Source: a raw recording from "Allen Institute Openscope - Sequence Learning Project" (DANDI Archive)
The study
Head-fixed mice on a running wheel passively watch three 2 s greyscale natural movie clips (A, B, C) during two-photon imaging of four visual areas. Sessions in random order precede and follow training with the fixed sequence A-B-C. The project asks whether cortical neurons come to predict a learned sequence, and whether this is common to several areas.

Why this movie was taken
It is one of many recordings, not chosen for its content. It is a random-order session, 22 min in, after 2 training sessions; awake female mouse, 109 days, Cux2-CreERT2;Camk2a-tTA;Ai93(TITL-GCaMP6f), lateromedial visual cortex (LM), one plane 175 µm deep. GCaMP6f in upper-layer excitatory neurons brightens when a cell fires. Left: fluorescence, fixed contrast. Right: same field as dF/F over each pixel's clip median, 0% black to 38% white; decreases are not shown and flickering speckle is noise. 142 frames, 0-59.26 s, about 0.42 s apart, each averaging 4 raw frames; 1.21 µm pixels. Motion-corrected, smoothed. Running speed 0 throughout. Onsets (s): A -1.2, 0.8, 12.8, 20.8, 36.8, 40.8, 58.8; B 26.8, 32.8, 34.8, 44.8; C 2.8, 8.8, 10.8, 16.8, 28.8, 42.8, 54.8, 56.8; grey 4.8, 6.8, 14.8, 18.8, 22.8, 24.8, 30.8, 38.8, 46.8-52.8 (four in a row).

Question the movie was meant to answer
Do cells in this field change in fluorescence during the minute, which ones and when, and is there any relation to the clips or grey screen?

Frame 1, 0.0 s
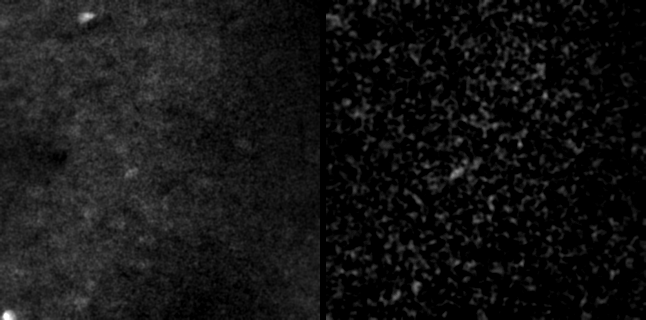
The layer 2/3 excitatory neurons of this awake mouse's LM are mostly quiet, set in a faint haze of GCaMP6f-filled dendrites and axons. LM is a higher visual area that receives strong input from V1. When one of its neurons fires, calcium enters through voltage-gated channels and binds GCaMP6f, which brightens within about a tenth of a second. In mouse visual cortex the signal falls by half in roughly 0.15 to 0.35 s once firing stops (PMC4177405), so a short burst may fill only one or two of these 0.42 s frames. Upper-layer firing is typically sparse, held down by inhibition, so few responders are expected. Because the clips come in random order, activity here can test visual drive or spontaneous firing, while a learned A-B-C expectation would be hard to isolate.

Clip A has been on for 1.2 s. One small cell near the centre of the field is raised above its own median, the clearest compact signal in dF/F, which suggests it fired recently; one frame cannot say whether the clip drove it. The two brightest bodies, near the upper edge and in the lower corner, show no matching rise, so they hold a steady high signal, perhaps from strong indicator expression or chronically high calcium. The dark patch beside the left edge is probably a blood vessel or its shadow.

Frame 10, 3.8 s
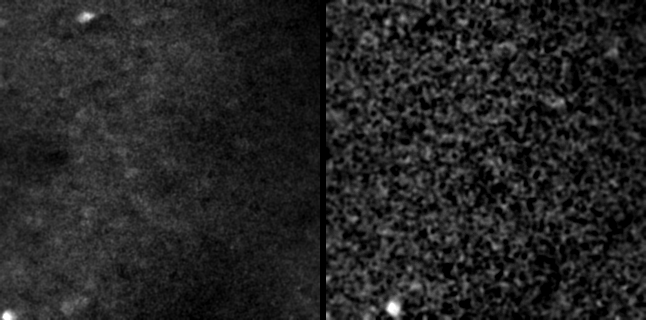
Three layer 2/3 neurons fire in turn, each separately from the others, which fits sparse coding in which few cells are driven past threshold at any moment. A cell in the lower left is silent at 0.4 s, brightens at 0.8 s as clip A restarts, peaks at 1.3 s and is lost by 1.7 s, so it fired at the change from one A to the next or to A's first features. A cell just above centre flares at 1.7 s, about 0.9 s into the second A, is much weaker at 2.1 s and gone by 2.5 s, as expected for a short burst. A neuron low at the right is faintly raised from 1.3 to 1.7 s. Another, near the lower edge beside a steadily visible neighbour, is bright at 3.4 s and still raised at 3.8 s, 0.6 to 1 s after C began. Features of A and C could drive these cells, but single events may equally be spontaneous.

The central cell seen at 0 s fades by 0.8 s and returns weakly at 2.1 s, 1.3 s into A. By 3.8 s the whole field is raised while its faint static structure is unchanged, so shared neuropil activity is likelier than a focus shift.

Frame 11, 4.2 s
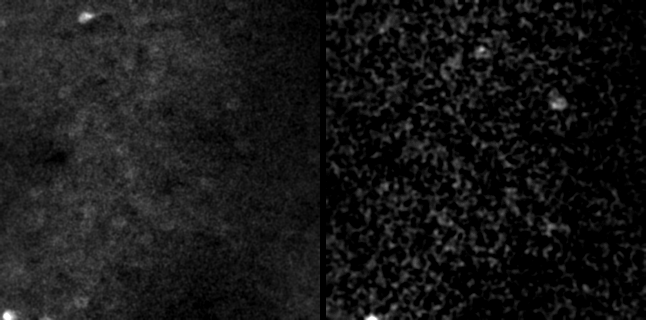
About 1.4 s into clip C, a different small set of layer 2/3 neurons is active, so firing is still passing between sparse, scattered cells. Two neurons in the upper right half of the field now stand above the noise. The one nearer the right side was already faintly raised at 3.8 s and shows as a small round body in raw fluorescence. A strong signal also appears in a cell cut by the lower edge. All three could be responding to late features of C, but C's next presentation, at 8.8 s, is needed to test that.

The neuron near the lower edge that was bright at 3.4 and 3.8 s is now lost in the noise. It had already begun to fall at 3.8 s, so ordinary calcium clearance after a brief burst explains the loss. The field-wide rise drops away in the same 0.4 s, and the tissue's static structure does not change with it, so a shared neuropil signal that ends quickly fits better than movement through the focal plane.

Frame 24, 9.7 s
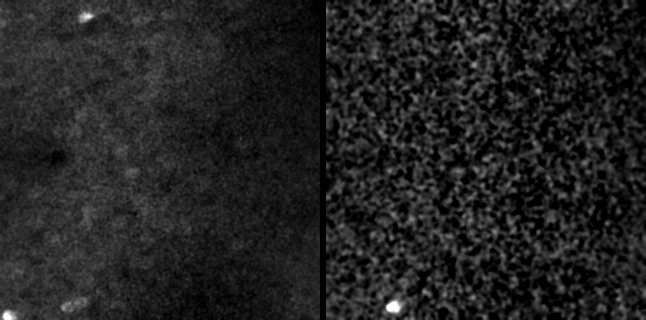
The LM network falls back to sparse background firing during grey, then one layer 2/3 neuron responds strongly after clip C returns. The three cells active at 4.2 s have faded by 5.0 s, as expected after short bursts. A different neuron near the lower edge is bright at 5.0 s, just after grey onset, and gone by 5.5 s. It may have fired late in C or to the offset, but one event cannot tell.

The grey is not silent. A body at the upper edge rises at 6.3 s and fades over the next two frames. A lower-left cell flares at 7.6 s, with no clip on the screen, and declines through 8.4 s, when a neighbour to its right rises. Such firing is probably spontaneous.

At 9.2 s, 0.4 s into C, the neuron beside the steadily visible neighbour brightens, and it is stronger at 9.7 s. It is the same cell that was bright at 3.4 to 3.8 s, so it has now fired in both Cs, 0.4 to 1 s after onset, which makes it a candidate for drive by an early C feature. Its neighbour shows no matching rise, so adjacent cells can fire independently. The 4.2 s cells are silent, but C has not yet reached 1.4 s.

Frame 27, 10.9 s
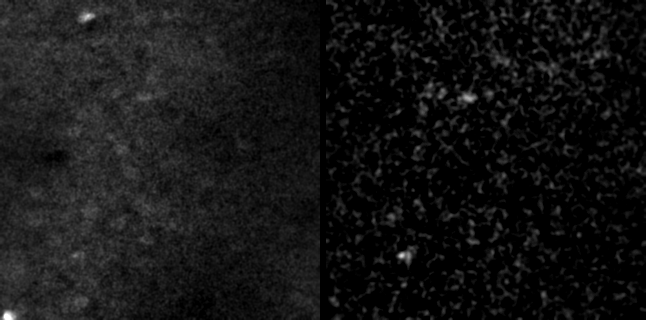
Firing in layer 2/3 of LM passes to other cells late in clip C, and the group active 1.4 s into the previous C does not clearly return. The strongly active lower-left neuron is down to a trace by 10.1 s, while its neighbour remains faintly visible in raw fluorescence. Its calcium was also gone about 1.4 s into the first C, so a brief burst that ends by mid-clip, followed by normal GCaMP6f decay, explains the loss. The whole field dims too, as it did late in the first C, which fits neuropil activity subsiding.

A neuron slightly above that pair rises weakly at 10.5 s, 1.7 s into C, and more strongly by 10.9 s, suggesting continued firing. An elongated signal above centre also appears at 10.9 s, perhaps a cell with part of a process. The frame at 10.9 s begins only 0.1 s after C restarted, so late first-C input, the clip change or spontaneous firing could all be involved.

At 10.1 and 10.5 s the 4.2 s cells stay within noise, which weakens the case for reliable C drive of that group.

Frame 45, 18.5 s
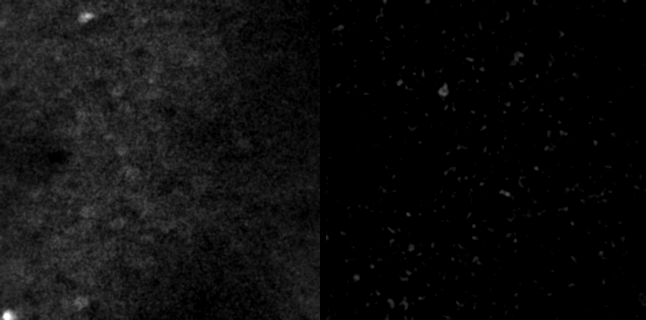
One layer 2/3 neuron is now a strong candidate for clip C drive, while clip A recruits another set. The C neuron beside the steady neighbour rises at 11.3 s, 0.5 s into the repeated C, with its largest response so far, and fades through 12.2 s. It fires again at 17.2 s, 0.4 s into the next C, and peaks at 17.7 s. All four Cs have now raised it 0.4 to 1 s after onset, and it stays silent through A and grey, as a cell tuned to an early C feature should.

At 13.0 s, just after A begins, the lower-left cell that fired at 0.8 s brightens again, with another in the right half. At 13.4 s, 0.6 s into A, two neurons low in the field follow; the one at the right was faintly raised at 1.3 s, also early in A. The cell just above centre that flared at 1.7 s is weakly raised at 13.9 s. A second A is thus engaging some of the same cells.

No cell stands out in grey at 16.0 s, but four scattered cells are raised at 16.8 s as C starts, one of them near-central and still bright at 17.2 s. By 18.5 s, late in C, the field dims as neuropil activity subsides.

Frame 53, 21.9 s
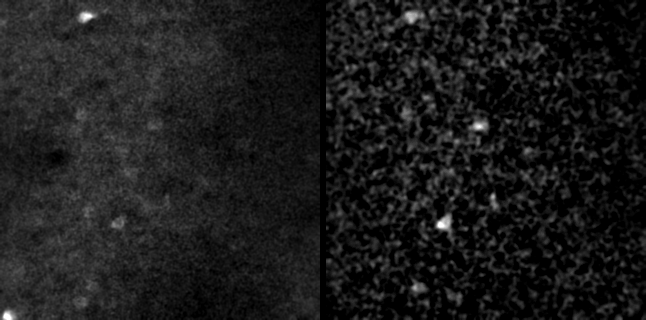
LM's upper-layer neurons go from near silence in mid-grey to several active cells during clip A. Just after C ends, at 18.9 s, a neuron in the upper right half and the usually steady member of the lower-left pair brighten, then fade by 19.3 to 19.8 s. Late-C or offset drive is possible.

In the frame starting at 20.6 s, 0.2 s before A, the bright upper-edge body and a cell at the lower left edge flare together. Neither stood out in earlier As, so they are probably spontaneous. The upper body weakens through 21.4 and 21.9 s, as GCaMP6f should after a burst. This corrects the first note: it is a neuron that can still respond.

Three cells then repeat what they did in the previous A. The cell low at the right rises at 21.4 s, 0.6 s into A, as at 13.4 s. The cell left of and below centre, also active at 13.4 s, rises at 21.4 s and strengthens to 21.9 s. The one just above centre rises at 21.9 s, 1.1 s into A, as at 13.9 s and near its 1.7 s delay. Matching delays make them good candidates for A drive, well above the accompanying rise in neuropil.

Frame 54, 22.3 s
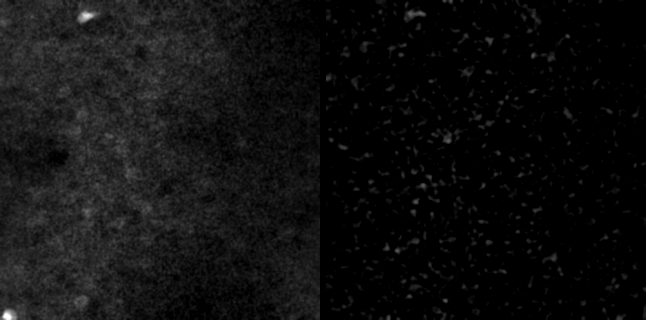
The A-responsive cells have finished their brief bursts, and LM falls quiet 1.5 s into clip A. The cell left of and below centre and the one just above centre are both in or near the noise by 22.3 s. GCaMP6f can lose most of a small transient within 0.4 s once firing stops, and the above-centre cell was also gone by this stage of the earlier As, so ordinary clearance explains the change.

The whole field dims in the same frame. It also dimmed late in the earlier A and C clips, and the tissue's static structure stays in place, so neuropil activity driven by the clip is probably subsiding; a focus shift is not needed. In visual cortex, neuropil responses to stimuli are strong and more reliable than those of neighbouring somata (PMC5519560).

The upper-edge neuron stays weakly raised, with residual calcium or a little continued firing after its 20.6 s flare. No new cell clearly responds late in A. A's return at 36.8 s will test the candidates again.

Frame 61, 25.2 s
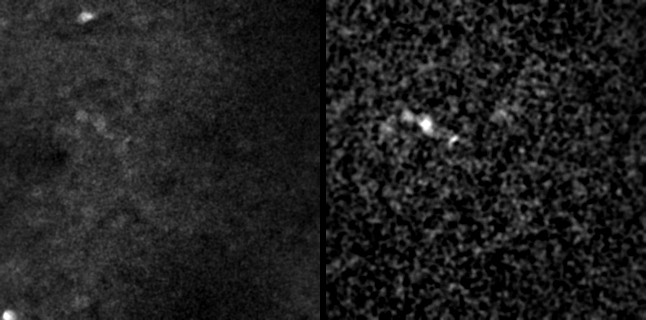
After more than 2 s in which no neuron clearly stands out, a small group of neighbouring LM neurons becomes active together during grey. Nothing had visibly changed on the screen, as one grey period simply continued into the next at 24.8 s, so spontaneous firing is more likely than visual drive. The upper-edge neuron's residual signal is lost in the noise by 22.7 s.

By 25.2 s, 2.4 s after A ended, two adjacent bodies and a smaller spot brighten in a row left of and above centre, all absent from dF/F at 24.8 s. A faint link joins them in raw fluorescence, so the smaller spot may be part of a process rather than another soma. Shared local input could recruit such neighbours together, unlike the more scattered firing seen earlier. The whole field has also risen, so a focus shift or shared neuropil activity may add to the signal, but the much stronger local rise points to real firing.

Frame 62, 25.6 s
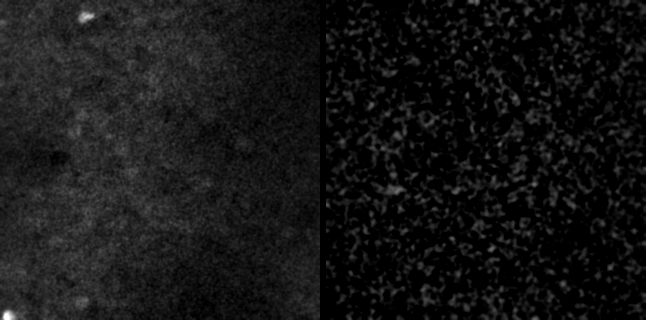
The group of neighbouring neurons that lit up at 25.2 s is lost into the noise by 25.6 s, still in grey. Both bodies and the smaller spot vanish together from dF/F and are no longer distinct in raw fluorescence, while the whole field dims. Other cells here also lose most of a transient within one 0.4 s frame, so a single short burst whose calcium is quickly cleared can explain it.

The surrounding static structure keeps its place and contrast through the rise and fall, which favours real, brief activity over a slice of tissue moving into view, although one frame cannot exclude a small axial movement. The faint process joining the spots leaves open whether this was two neighbours firing together, or one cell with a dendrite passing close to another. Nothing on the screen changed, so the event was probably spontaneous.

No other neuron clearly responds, leaving a quiet baseline before B's first onset at 26.8 s.

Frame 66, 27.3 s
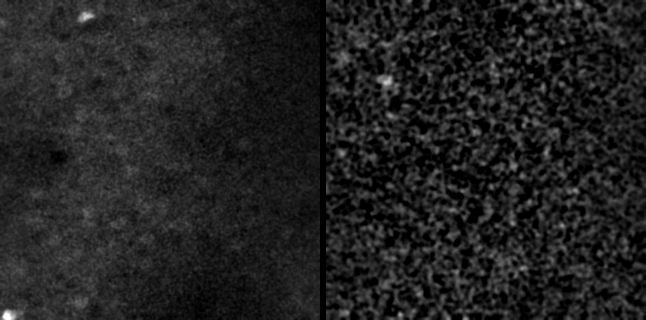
The LM neurons stay close to silent through the last of the grey and the first 0.1 s of clip B. One layer 2/3 neuron then stands out at 27.3 s, 0.5 s after B began. It lies in the upper left of the field, below the upper-edge neuron, and shows no signal at 26.9 s. Retinal input usually reaches mouse visual cortex within about 0.1 s, so the delay allows drive by B's onset or early features. A single event could also be spontaneous, and B's returns at 32.8 and 34.8 s will test this.

The whole field also brightens at 27.3 s from its low at 26.9 s. Clips A and C have brightened it at or soon after their onset too, so B is probably exciting many dendrites and axons at once, although smaller rises occurred in grey. The static tissue structure does not change, which argues against a focus shift. The upper-left neuron exceeds this background, which favours real firing.

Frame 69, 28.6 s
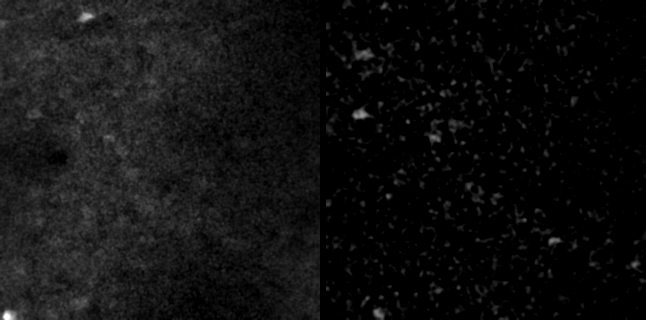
Several layer 2/3 neurons are active one after another as clip B runs, which fits sparse cells each following different moments of the clip, or spontaneous firing. The upper-left neuron is still equally raised at 27.7 s and lost by 28.2 s, so it probably fired for more than one frame. A cell at the lower edge, toward the left, appears at 27.7 s and stays raised through 28.6 s, suggesting continued spiking.

At 28.2 s, 1.4 s into B, a small neuron low at the right flares abruptly and is about half as strong 0.4 s later, as expected for calcium clearance. It lies above and to the left of the cell active at 13.4 and 21.4 s, some 50 to 60 µm away, so A and B engage different neurons in this part of the field.

By 28.6 s the field dims, as it has late in A and C, probably as neuropil activity subsides. Two cells above the vessel shadow and one left of centre nevertheless rise. Late-B features may drive them, but one event each cannot separate that from spontaneous firing.

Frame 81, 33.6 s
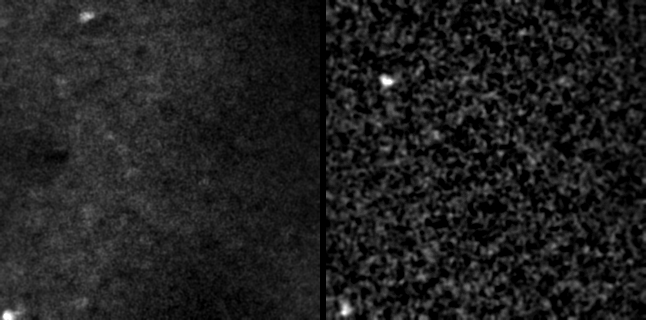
Two layer 2/3 neurons now show what clip drive would predict, each firing when "its" clip returns. At 29.4 s, 0.6 s into clip C, the lower-left neuron beside the steadily visible neighbour brightens strongly, and it fades through 29.8 s. It has now been active in all five C presentations, always 0.4 to 1 s after onset.

Other firing is less tied to the screen. A cell near the upper left corner flares at 29.0 s, just after C begins. In grey, a cell at the lower left edge, also seen at 20.6 s, is raised at 31.5 and 31.9 s. The lower-left cell that flared in grey at 7.6 s flares again at 32.4 s, with B still 0.4 s away. It has fired late in grey twice, which may be spontaneous.

At 33.6 s, 0.8 s into the second B, a neuron in the upper left flares after starting to rise at 33.2 s. It is the one active 0.5 to 0.9 s into the first B, so the matching delay favours drive by the same early features. The field rises both times, probably as neuropil responds, but the cell far exceeds its surroundings. B's return at 34.8 s will test this again. A cell beside the bright corner body also rises, without a comparable response noted in the first B.

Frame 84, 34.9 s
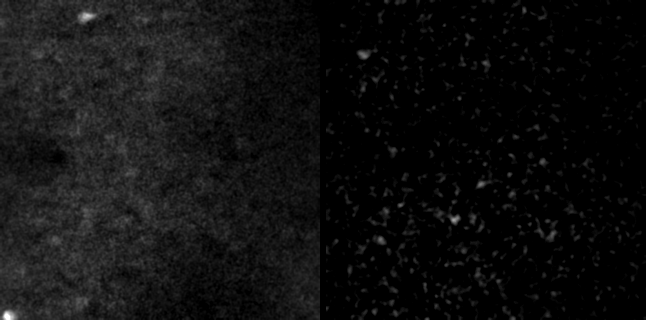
As the second clip B runs on, firing passes to another layer 2/3 neuron near the one that flared at 33.6 s. This cell, closer to the upper left corner, brightens at 34.0 s, 1.2 s into B, holds its signal at 34.5 s and weakens by 34.9 s, even as the field dims. This looks like continued firing followed by calcium clearance. It was weakly raised at 28.6 s, late in the first B, so late-B features may drive it.

The 33.6 s flare is down to a trace at 34.0 s. That is a usual rate of loss for brief bursts in this field, and in the first B this neuron was likewise gone by mid-clip, so it remains a good candidate for early-B drive. The cell beside the bright corner body stays raised at 34.0 s, then fades.

The small low-right neuron of 28.2 s is raised again at 34.0 and 34.5 s, 1.2 to 1.7 s into B, more weakly but at a matching delay. Different neurons are thus marking early and late B. A faint lower-left body rises slightly at 34.5 s. The third B is only 0.1 s old, too early for its test.

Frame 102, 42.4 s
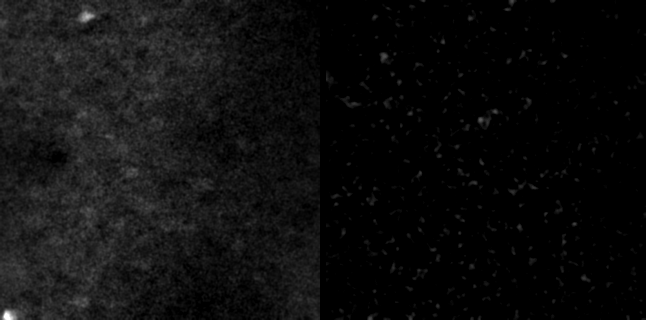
Two layer 2/3 neurons give clear evidence of drive by clip A. The one low at the right peaks at 37.4 s, 0.6 s into A, and stands out in raw fluorescence. It begins to rise at 41.2 s, 0.4 s into the next A, and is equally strong at 41.6 s, after grey in which it stayed silent. All five As since 0.8 s now match at 0.4 to 1 s, with response size varying. The cell just above centre peaks slightly later, at 37.8 and 42.0 s, and keeps a trace at 42.4 s; it too has fired in all five As, at 0.8 to 1.3 s. The two therefore mark successive moments of the clip.

In the third B, the upper-left B neuron rises weakly near 35.7 s, 0.9 s in. The small low-right neuron, distinct from the A cell, flares at 36.1 s, 1.3 s in, as in the two earlier Bs, and the cell near the upper left corner flares strongly at 36.6 s, making three late-B events. At 37.0 s, just after A begins, the lower-left cell of 0.8 and 13.0 s fires again; it did not at 20.8 or 40.8 s, when A followed grey.

A single cell in the upper left flares at 39.5 s in grey, so not all firing follows the clips.

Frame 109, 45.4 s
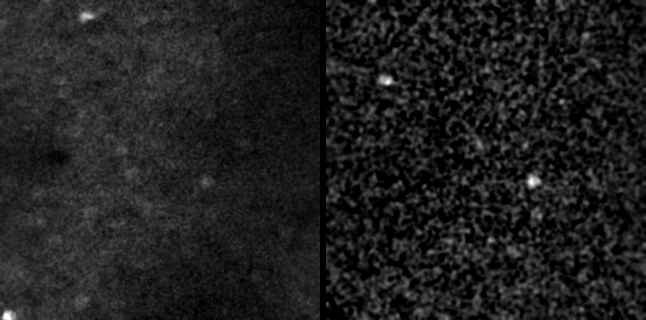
The lower-left neuron beside its steady neighbour gives the strongest case yet for drive by clip C. It rises at 43.3 s, 0.5 s into C, and is stronger at 43.7 s, when it also stands out in raw fluorescence. It has now been active in all six Cs, always beginning 0.4 to 0.6 s after onset, as a cell tuned to one early feature of the clip should be.

Two other neurons flare at 43.7 s, one above centre with a ring-like soma and one below centre. All three fall sharply by 44.1 s, and only the one above centre keeps a clear trace, as expected when a brief burst ends. With no strong responses in earlier Cs, the other two may be less reliable C cells or spontaneous. The field dims by 44.6 s as C ends.

The low-right A cell is weakly raised at 44.6 and 45.0 s, spanning the end of C and B's onset, so its firing is not exclusive to A.

At 45.4 s, 0.6 s into B, the upper-left B candidate brightens at its usual delay. It has now fired in all four Bs, though weakly in the third. A cell right of centre also rises, plain in raw fluorescence, without a response noted in earlier Bs.

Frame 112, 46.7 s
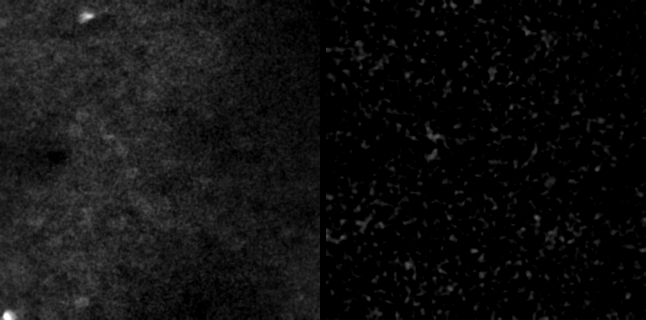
As clip B runs to its end, LM's active layer 2/3 set falls away to near silence, with one modest late response. The upper-left B neuron drops to a trace by 45.8 s and the cell right of centre is lost. Both fit brief bursts, since GCaMP6f elsewhere in this field often keeps only about a quarter of its peak one frame later.

At 46.2 s, 1.4 s into B, the small neuron low at the right rises, then fades by 46.7 s. It has now been active 1.2 to 1.8 s into all four Bs, so it is a good candidate for drive by a late-B feature and complements the upper-left neuron's early response. The cell near the upper left corner, active late in the other three Bs, does not clearly follow this time.

The field dims in steps to 46.7 s, as it has toward the end of the earlier Bs, which suggests that a shared neuropil response follows the clip's time course. The four grey periods from 46.8 s will give a baseline without clips.

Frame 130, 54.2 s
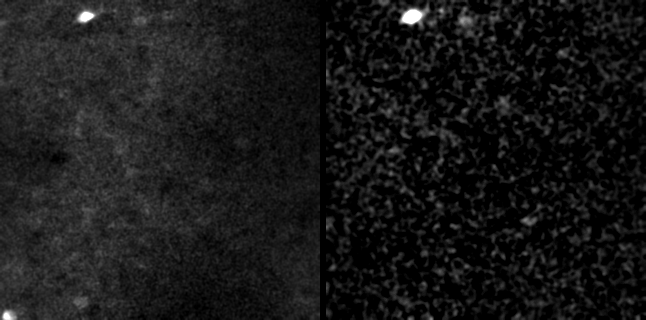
Without clips, LM's upper layer stays near silence, then two distant neurons fire while the screen is still grey. A small cell low at the right is raised at 47.1 s, 0.3 s after B ended, and little stands out from 47.9 to 51.7 s. A small neuron below and right of centre then fires from 52.1 s, 5.3 s into grey, and peaks at 53.0 s. The upper-edge neuron begins to fire at 52.5 s. At 53.0 s its soma and radiating dendrites fill with calcium signal. Back-propagating spikes opening dendritic calcium channels probably explain this, and the branching outline makes a plane shift an unlikely cause. With the screen unchanged, spontaneous firing or internal state is likelier than visual drive.

The dendrites are lost in the noise by 53.4 s, one frame later, while the soma remains bright through 54.2 s. Thin processes, with more membrane per volume, clear calcium faster, and the most intense firing may also have been confined to that moment. The small neuron stays strong at 53.4 s and keeps only a trace at 54.2 s. A body beside the upper-edge neuron rises weakly at 54.2 s.

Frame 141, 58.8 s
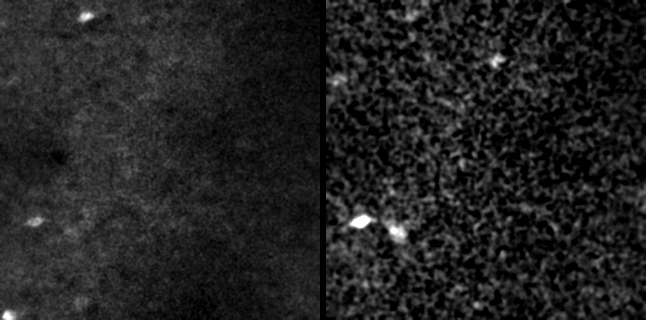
The lower-left C neuron fires again in both repeats of clip C, confirming visual drive as the best explanation. It is bright at 55.5 s, 0.7 s into C, and at 57.6 s, 0.8 s into the next, its largest response of the minute, and each time it fades over the next frame or two. It has now been active in all eight Cs at a consistent delay. The neurons above and below centre that flared with it at 43.7 s rise again, more weakly, at 55.5 to 55.9 s, so they may be less reliable C cells.

The upper-edge neuron stays raised through both Cs, dips at 56.7 s, rises again at 57.2 s and nears baseline only by 58.8 s. One burst at 53.0 s should clear sooner, so it probably kept spiking, with little relation to the clips.

At 58.8 s two other lower-left neurons flare, the left one strongly. This frame opens as clip A starts, so the clip change, late-C input or spontaneous firing are all possible. The left one and a cell above centre were also raised together at 55.1 s, 0.3 s after grey gave way to C. Both moments follow a clip change, so a shared onset input could explain the pairing.

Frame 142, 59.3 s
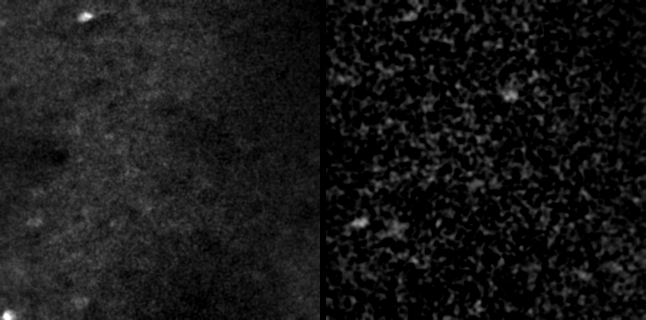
Two lower-left neurons come down from their 58.8 s flare, as GCaMP6f should once firing slows or stops. Both keep a trace at 59.3 s, the left one more clearly. The field dims slightly from its high at A's onset, as in earlier As.

The weak cell above centre is lost, while another, slightly below and right of it, rises 0.5 s into clip A. It is probably the second above-centre cell that fired at 37.4 s, 0.6 s into an earlier A, and not the A candidate nearer the centre. Low at the right, where the main A cell lies, there is at most a faint rise, and the recording ends before its usual peak, so this final A neither confirms nor excludes its drive.

Over the minute, firing is sparse and mostly brief, yet part of it follows the clips closely. The lower-left C neuron, active in all eight Cs, best supports clip drive; two A neurons in all five full As and two B neurons in all four Bs support it too, while the upper-edge neuron fires largely independently. Learned expectation cannot be judged here.

